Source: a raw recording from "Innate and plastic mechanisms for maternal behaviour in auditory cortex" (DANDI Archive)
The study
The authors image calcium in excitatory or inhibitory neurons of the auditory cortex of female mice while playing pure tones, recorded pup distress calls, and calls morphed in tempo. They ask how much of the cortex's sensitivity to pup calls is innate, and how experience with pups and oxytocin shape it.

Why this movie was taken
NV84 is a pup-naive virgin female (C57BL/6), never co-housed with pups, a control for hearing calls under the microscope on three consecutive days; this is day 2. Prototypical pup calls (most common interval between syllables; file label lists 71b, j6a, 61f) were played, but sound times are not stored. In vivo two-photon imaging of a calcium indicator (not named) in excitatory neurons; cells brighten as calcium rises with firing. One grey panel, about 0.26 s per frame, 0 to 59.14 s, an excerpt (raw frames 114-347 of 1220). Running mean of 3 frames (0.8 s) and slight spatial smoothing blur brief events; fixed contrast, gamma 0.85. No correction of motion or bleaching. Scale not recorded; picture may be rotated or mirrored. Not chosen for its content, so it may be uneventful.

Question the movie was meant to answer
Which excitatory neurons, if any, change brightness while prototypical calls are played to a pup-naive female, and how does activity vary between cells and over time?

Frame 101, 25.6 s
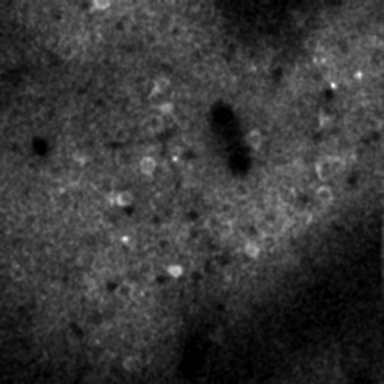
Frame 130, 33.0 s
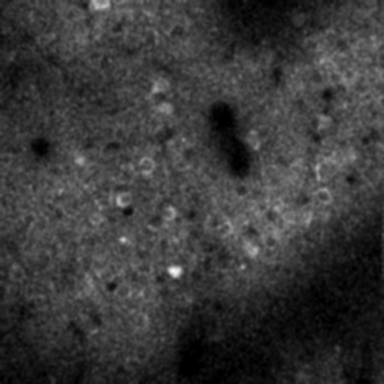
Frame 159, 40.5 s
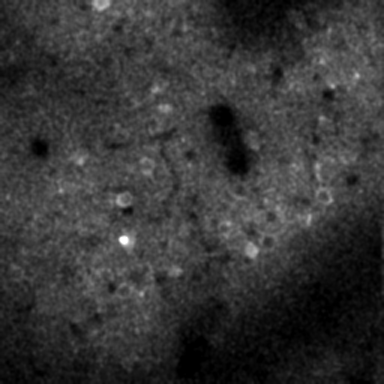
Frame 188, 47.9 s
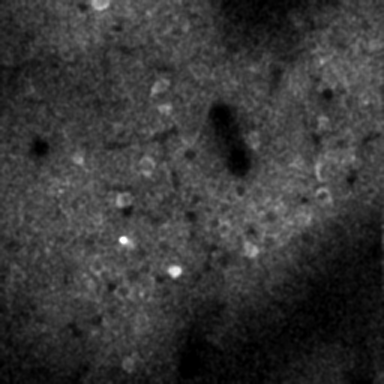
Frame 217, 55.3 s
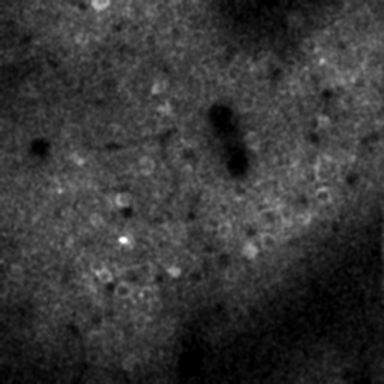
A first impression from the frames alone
One excitatory neuron bursts at near-regular 3.0-3.8 s intervals for about 20 s after much longer gaps. Seen: seven successive rises of the compact neuron begin about 3.0-3.8 s apart from 31 to 51 s. Before that its rises are further apart (about 17.9, 25.5 and 31.2 s), and the next one after 51 s comes only near 57.9 s. It returns to the same place and shape each time. Known: a neuron in auditory cortex can be paced by a repeated sound, and slow network or intrinsic bursting can also give intervals of seconds. Inference: a paced episode may begin near 31 s, but the regularity was noticed afterwards and comes from one cell.

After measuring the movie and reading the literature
One neuron's evenly spaced bursts, cause untested
One very active auditory-cortex neuron flared seven times at roughly three-to-four-second spacing for 20 seconds, but this was one bout in one cell, it was absent from two other recordings of that cell, and whether sounds set the timing could not be tested.

First, what could not be tested: sound pacing needs call times and the full unsmoothed recording, and neither is available. The same cell in two other movies did not repeat the pattern.

A compact, very bright neuron in this pup-naive female's auditory cortex fires large calcium bursts through the minute. After drift correction, using the rim because the soma clips, its rises begin at 31.0, 34.3, 37.9, 41.2, 45.1, 48.1 and 50.7 s, after earlier gaps of 16.6, 7.7 and 5.6 s. So seven rises in one cell are seen. Neither motion nor field-wide brightness makes them: 4 of 4 control cells stay flat.

How regular are they? Two rises are weak and the last two ride on a plateau that in the core begins at 47.4 s. The interval variation of 0.12-0.14 beats random trains with short gaps, but not within-bout trains with a 2.6-s gap (p 0.11-0.21), nor the train with all small rises counted and a 2-s gap (p 0.35). An event-free recurrence at 3.58 s has p = 0.02, which becomes 0.05 or 0.26 after allowing for the 18 active regions. I suspected that the running mean and slow indicator decay manufacture evenness by merging close bursts. Simulation did not support this: only 0-8% of runs were as even. Excerpting does matter: 232 of the raw frames hold one bout.

Is it sound? Several hints favour a shared timing. One neighbour has a 3.3-s recurrence (p 0.03-0.05), brightens after the seven bursts (p 0.026) and rises near 4 of 7 (p 0.08). Tissue brightness follows all 11 onsets (p 0.035) but not the train (p 0.17). Against it, other cells show no specific 3.5-s component once other bands are examined. Tissue shows no such rhythm, but injected responses of 5% were also missed there, so that absence is weak.

My reading is that a very active cell entered a dense run of bursts and a short stretch, chosen afterwards, looks even; about 0.50. Sound driving with skips (0.27) and a brief local rhythm (0.18) remain open. Sparse activity with a few very active cells is known in auditory cortex, and slow periodic bursting is known in the accessory olfactory bulb. The source paper could not be opened. The deciding test is all 1220 raw frames of this cell aligned to the calls.

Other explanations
1. Sound-driven with skips, or sharing a sound-set tempo (about 0.27). For: all 11 onsets cluster at 3.32 s (R 0.75; p 0.004 with a 1-s gap, 0.05 with 2 s, 0.10 with 2.5 s); one nearby cell at (124,240) has its own 3.3-s recurrence (p 0.03-0.05) and rise coincidence p 0.063, is brighter after the seven bursts (p 0.026), and rises within 0.8 s of 4 of 7 (1.7 expected, p 0.08); tissue brightness rises with all 11 onsets (p 0.035) but not with the train alone (p 0.17); other cells, 3.2-3.8 s band p 0.007 here. Against: that band is p 0.20 with a windowed spectrum and other bands were as strong; population locking p 0.175; 0 of 2 other movies. Tissue has no rhythm near 3.45 s (p 0.875), but this counts for little: injected 5% responses were also missed (p 0.185).
2. Intrinsic or local-network slow rhythm (about 0.18). For: the neighbour partly shares the tempo, most cells do not. Against: one bout, 0 of 2 other movies.
3. Motion, focus, display or averaging artefact alone (about 0.05). Against; stable soma in a check. Clipping does distort the large events.

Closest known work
Nearest opened: PMC7244196 (passages), infra-slow periodic bursting of mitral cells in the mouse accessory olfactory bulb, intrinsic or entrained. Same: slow calcium bursts recurring in cells. Differs: other structure, persistent, synchronised in ensembles. Left as new: only one possible 20-s bout in one auditory-cortex cell.
PMC2214813 (passages): sparse, heterogeneous, lognormal activity in awake rat auditory cortex with a few very active cells; no paced bursts of seconds in the passages read.
PMC8387235 (passages): pup-call responses in virgin auditory cortex by units and photometry; no single-cell slow pacing in passages read.
PMC13321355 (passages): cites the source paper; no single-cell pacing seen.
PMC7259746 (passages): burstier, more predictable single-cell firing in NREM sleep; state unknown here.
PMC10372447 (passages): layer 5 auditory imaging, response correlations; no pacing in passages read.
PMC13431271 (passages): auditory cortex calcium activity in lactating mice; no pacing in passages read.
PMC10070758 (abstract only): 0.4 Hz prefrontal and hippocampal rhythm in awake rats; not a single auditory cell.

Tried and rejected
Smoothing plus slow decay as the maker of the regularity: reproduced it in only 0-8% of simulated runs, so I no longer rely on it. Motion and bulk brightness: rejected. Shared pacing of all cells: 3.2-3.8 s band p values in the six movies were 0.007, 0.013, 0.040, 0.062, 0.043, 0.025, but with a windowed spectrum and control bands they were not specific (0.20, 0.35, 0.05, 0.14, 0.15, 0.31). Tissue excess near 0.29 Hz was not significant against an autoregressive null (combined p 0.42 at 3.45 s); that null test is insensitive. A 5.13-s tissue rhythm in the tone movie (p 0.005) shows it can detect a large rhythm only. Injected 3.5-s pacing in cells reached p < 0.05 in four of six movies, though three of these were below 0.05 before injection; it was missed in rec_15980739 and rec_15980689.

